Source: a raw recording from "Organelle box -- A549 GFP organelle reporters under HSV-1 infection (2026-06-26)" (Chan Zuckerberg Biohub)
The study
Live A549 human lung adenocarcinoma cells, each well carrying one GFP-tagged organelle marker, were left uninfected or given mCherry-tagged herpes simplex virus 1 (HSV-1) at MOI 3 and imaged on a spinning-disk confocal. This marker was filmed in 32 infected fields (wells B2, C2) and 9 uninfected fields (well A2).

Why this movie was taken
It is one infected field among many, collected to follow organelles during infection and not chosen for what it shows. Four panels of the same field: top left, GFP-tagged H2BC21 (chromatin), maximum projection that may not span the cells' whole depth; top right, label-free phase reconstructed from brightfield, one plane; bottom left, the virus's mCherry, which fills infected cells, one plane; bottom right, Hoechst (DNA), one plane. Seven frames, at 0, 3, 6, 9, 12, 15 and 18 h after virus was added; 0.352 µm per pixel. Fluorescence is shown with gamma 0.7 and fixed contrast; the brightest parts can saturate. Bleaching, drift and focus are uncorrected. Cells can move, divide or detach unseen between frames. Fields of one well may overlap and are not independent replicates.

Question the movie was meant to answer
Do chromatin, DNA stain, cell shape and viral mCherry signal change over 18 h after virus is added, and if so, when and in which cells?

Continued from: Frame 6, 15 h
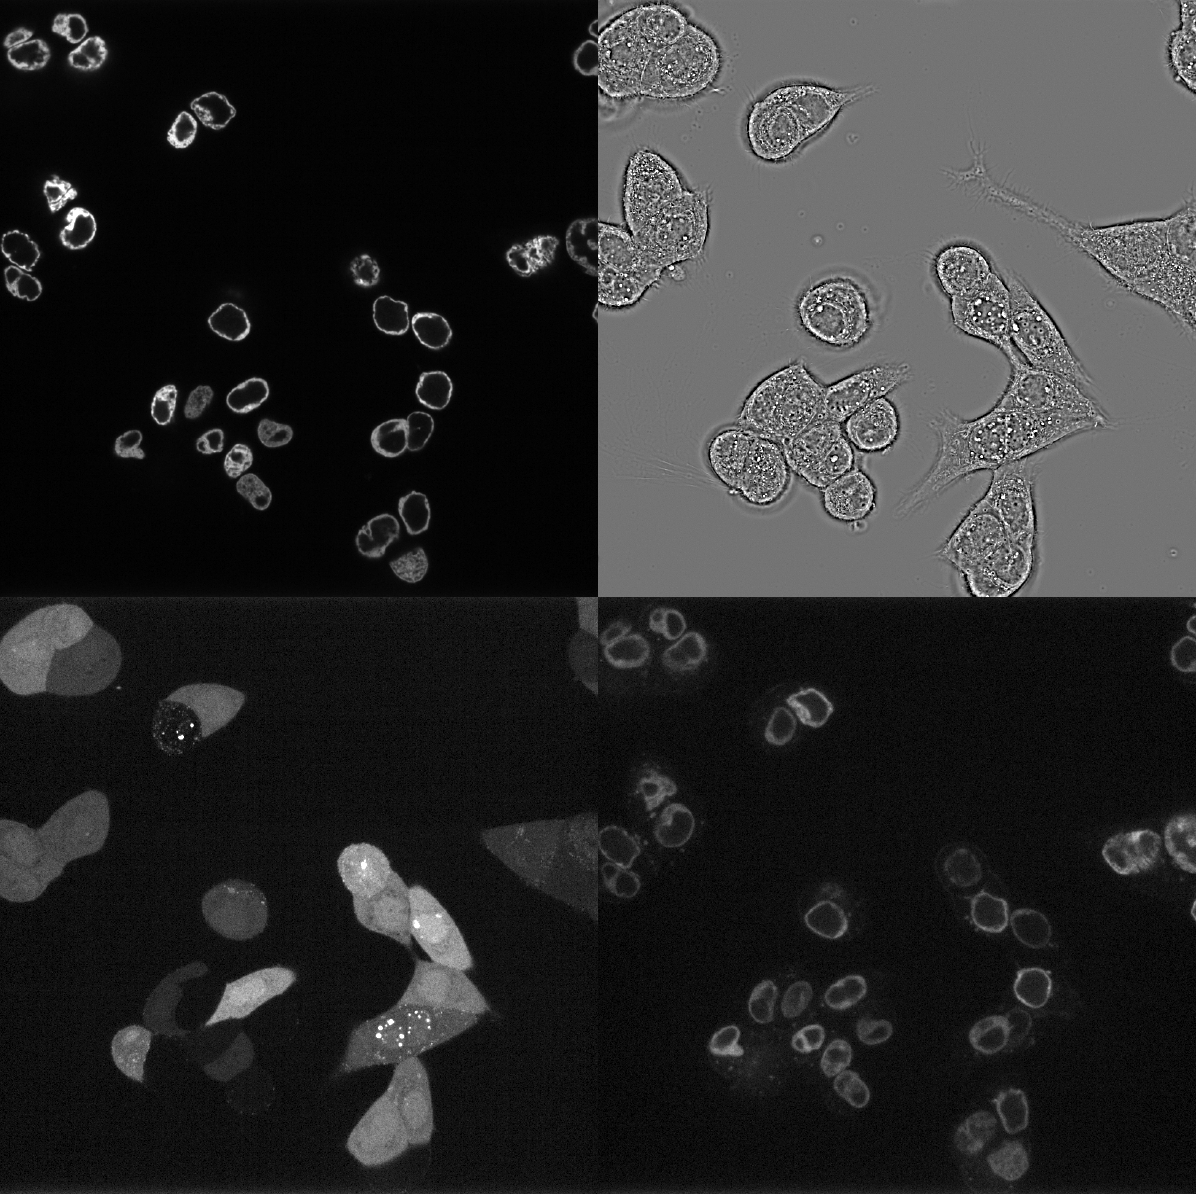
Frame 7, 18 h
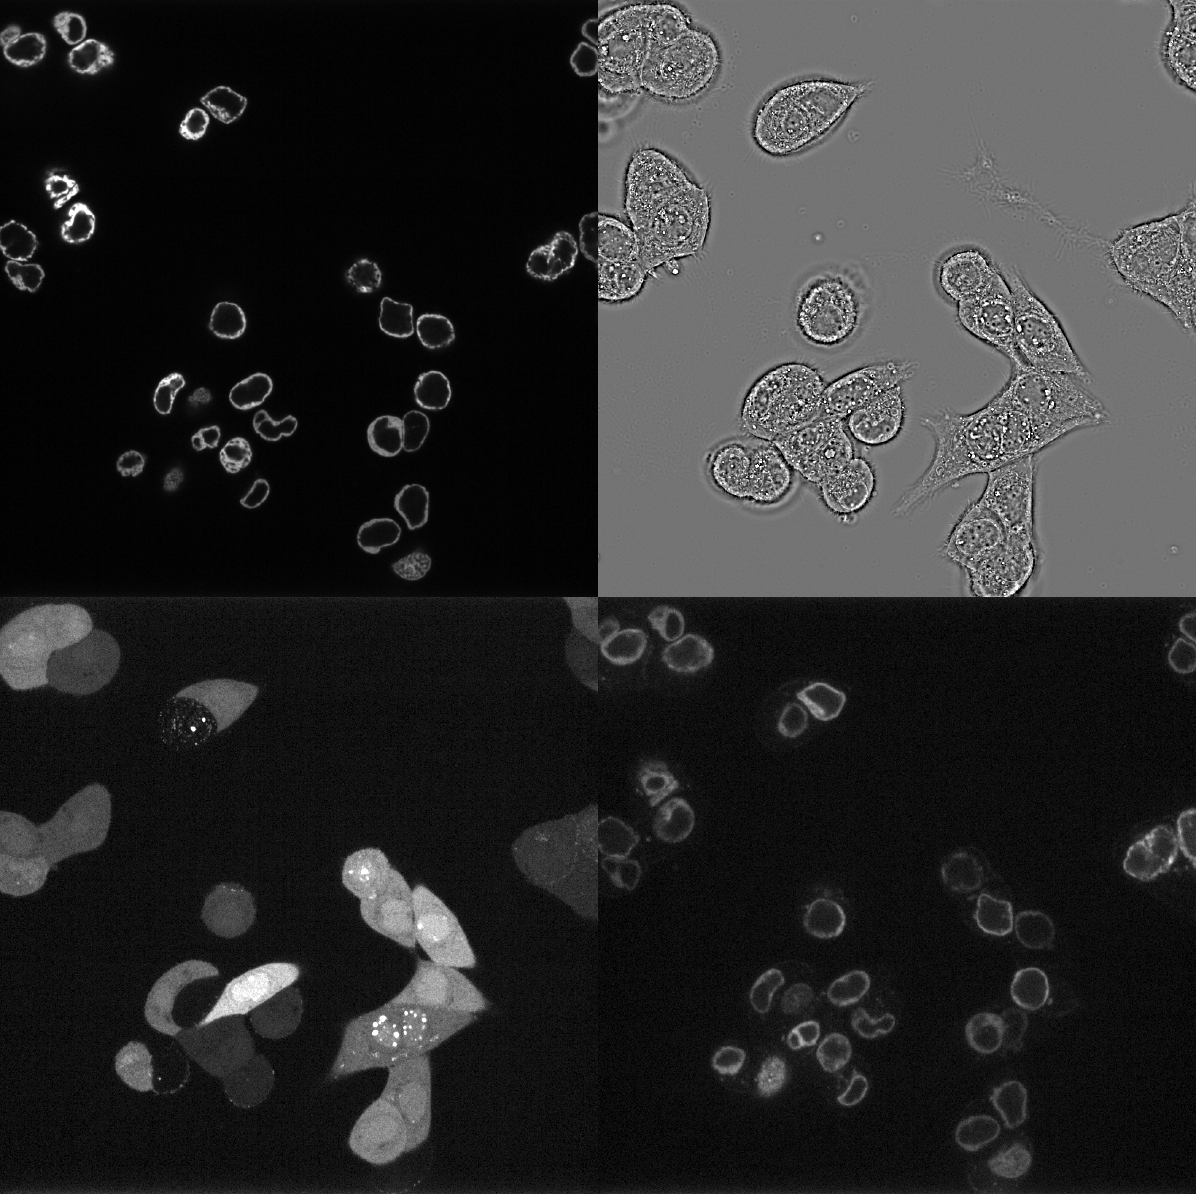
Viral remodelling has now reached most of the remaining filled nuclei in the central island. Two that were still largely filled at 15 h, with only a small cavity each, now have H2BC21-GFP and Hoechst confined to rims, one folded and one crescent-shaped, as faint mCherry rises in their cells. The elongated cell's mCherry has brightened again, including inside its hollow nucleus, so the chromatin-poor cavity is accessible to reporter protein and not empty. In the lower infected pair, a lobed nucleus crossed by chromatin has opened into a single cavity.

The tailed cell, now packed against the right-hand spread cell, has withdrawn its long arm, leaving a thin remnant, probably as adhesions failed. First-wave cells still retain mCherry, arguing against widespread membrane rupture despite advanced infection.

Not every cell follows: the lower-edge nucleus remains textured without clear diffuse reporter. The left spread cell's nucleus is distinct again, with strong Hoechst, weak H2BC21-GFP, no diffuse mCherry and less than half its 12 h area; with its cell rounded, condensation or simple loss of spreading could explain that. Across 18 h, clearing and detectable mCherry usually arrive within the same 3 h interval; where they separate, either can come first. Rounding tracks neither reliably.

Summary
These A549 cells passed through HSV-1 infection asynchronously, and host chromatin followed viral progress more closely than cell shape did. At 0 h, H2BC21-GFP and Hoechst filled interphase nuclei and no mCherry was detectable. By 3 h many cells had retracted, while only two carried a trace of reporter. By 6 h several cells made mCherry, and most of the brightest had chromatin in rims and strands around cavities, probably viral replication compartments. At 9 h, separate holes in the right-hand chain had given way to one dominant cavity per nucleus, consistent with compartments growing and merging. From 12 to 18 h a second wave hollowed nuclei in the central island and top-left cluster, from slow infection or local spread. Chain nuclei became thin chromatin rims, yet their cells kept mCherry, so most were not leaking. Some cells rounded or withdrew processes late, while others stayed spread. A few nuclei remained filled at 18 h. Two uninfected fields did the opposite: cells spread and divided, and nuclei stayed filled.

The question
Partly answered: all four readouts change, but exact order is not settled. Shape changes first (3 h), in cells that later do and do not express mCherry. Cell cover falls from about 58% to 36% of the field by 18 h, against a rise from 69% to over 90% in two uninfected fields, so retraction goes with virus exposure, though inoculum effects remain possible. H2BC21-GFP and Hoechst move to rims together from 6 h (one nucleus at 3 h), expand at 9 h, and reach the later group at 12–18 h. Overall Hoechst dimming is not specific, since uninfected nuclei dim too. mCherry is at trace level in two cells at 3 h, clear in several at 6 h, fills the chain at 9 h and reaches the island at 12–18 h. In most tracked cells hollowing and reporter appear in the same 3 h interval. Reporter comes first in one upper-pair cell (6 then 9 h), an island cell and part of the top-left cluster (12 then 15–18 h). The lobed nucleus at left hollows from 9 h and never gains reporter. No mitosis is seen here, whereas uninfected fields show mitotic figures, fitting the cell-cycle arrest known in HSV-1 infection (PMC5676043), though seven frames could miss some. Three-hour gaps, focus differences and few fields limit the answer.

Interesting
1. A cell in the upper pair has rimmed chromatin at 15–18 h but mainly mCherry puncta, with at most faint diffuse signal. Its virus may express little reporter, or the puncta may be engulfed debris in a stressed cell. The left lobed nucleus, hollow with no reporter at all, poses the same problem. Infection is moderately likely, since such hollow nuclei are essentially absent from the uninfected fields; staining for ICP4 and ICP8 would test it.

2. In the central island at 15–18 h, an mCherry-positive cell curves around an area with little or no reporter containing a filled nucleus, while its own hollow nucleus lies to one side. It may be enveloping a less infected neighbour, or the two may simply overlap. Confidence is low; 3D imaging with a membrane dye would distinguish them.

3. Early onset does not predict final brightness: the island's elongated cell, positive from 12 h, is the brightest cell by 18 h, while the round cell above the island, faintly positive at 6 h, levels off from 12 h at roughly a sixth of that. Viral genome number or host shutoff may set reporter output; in fibroblasts too, timing and rate of HSV-1 expression vary between cells (PMC6570482). Confidence is moderate, because single-plane imaging and cell thickness matter; whole-cell volumetric imaging with genome counts would test it.

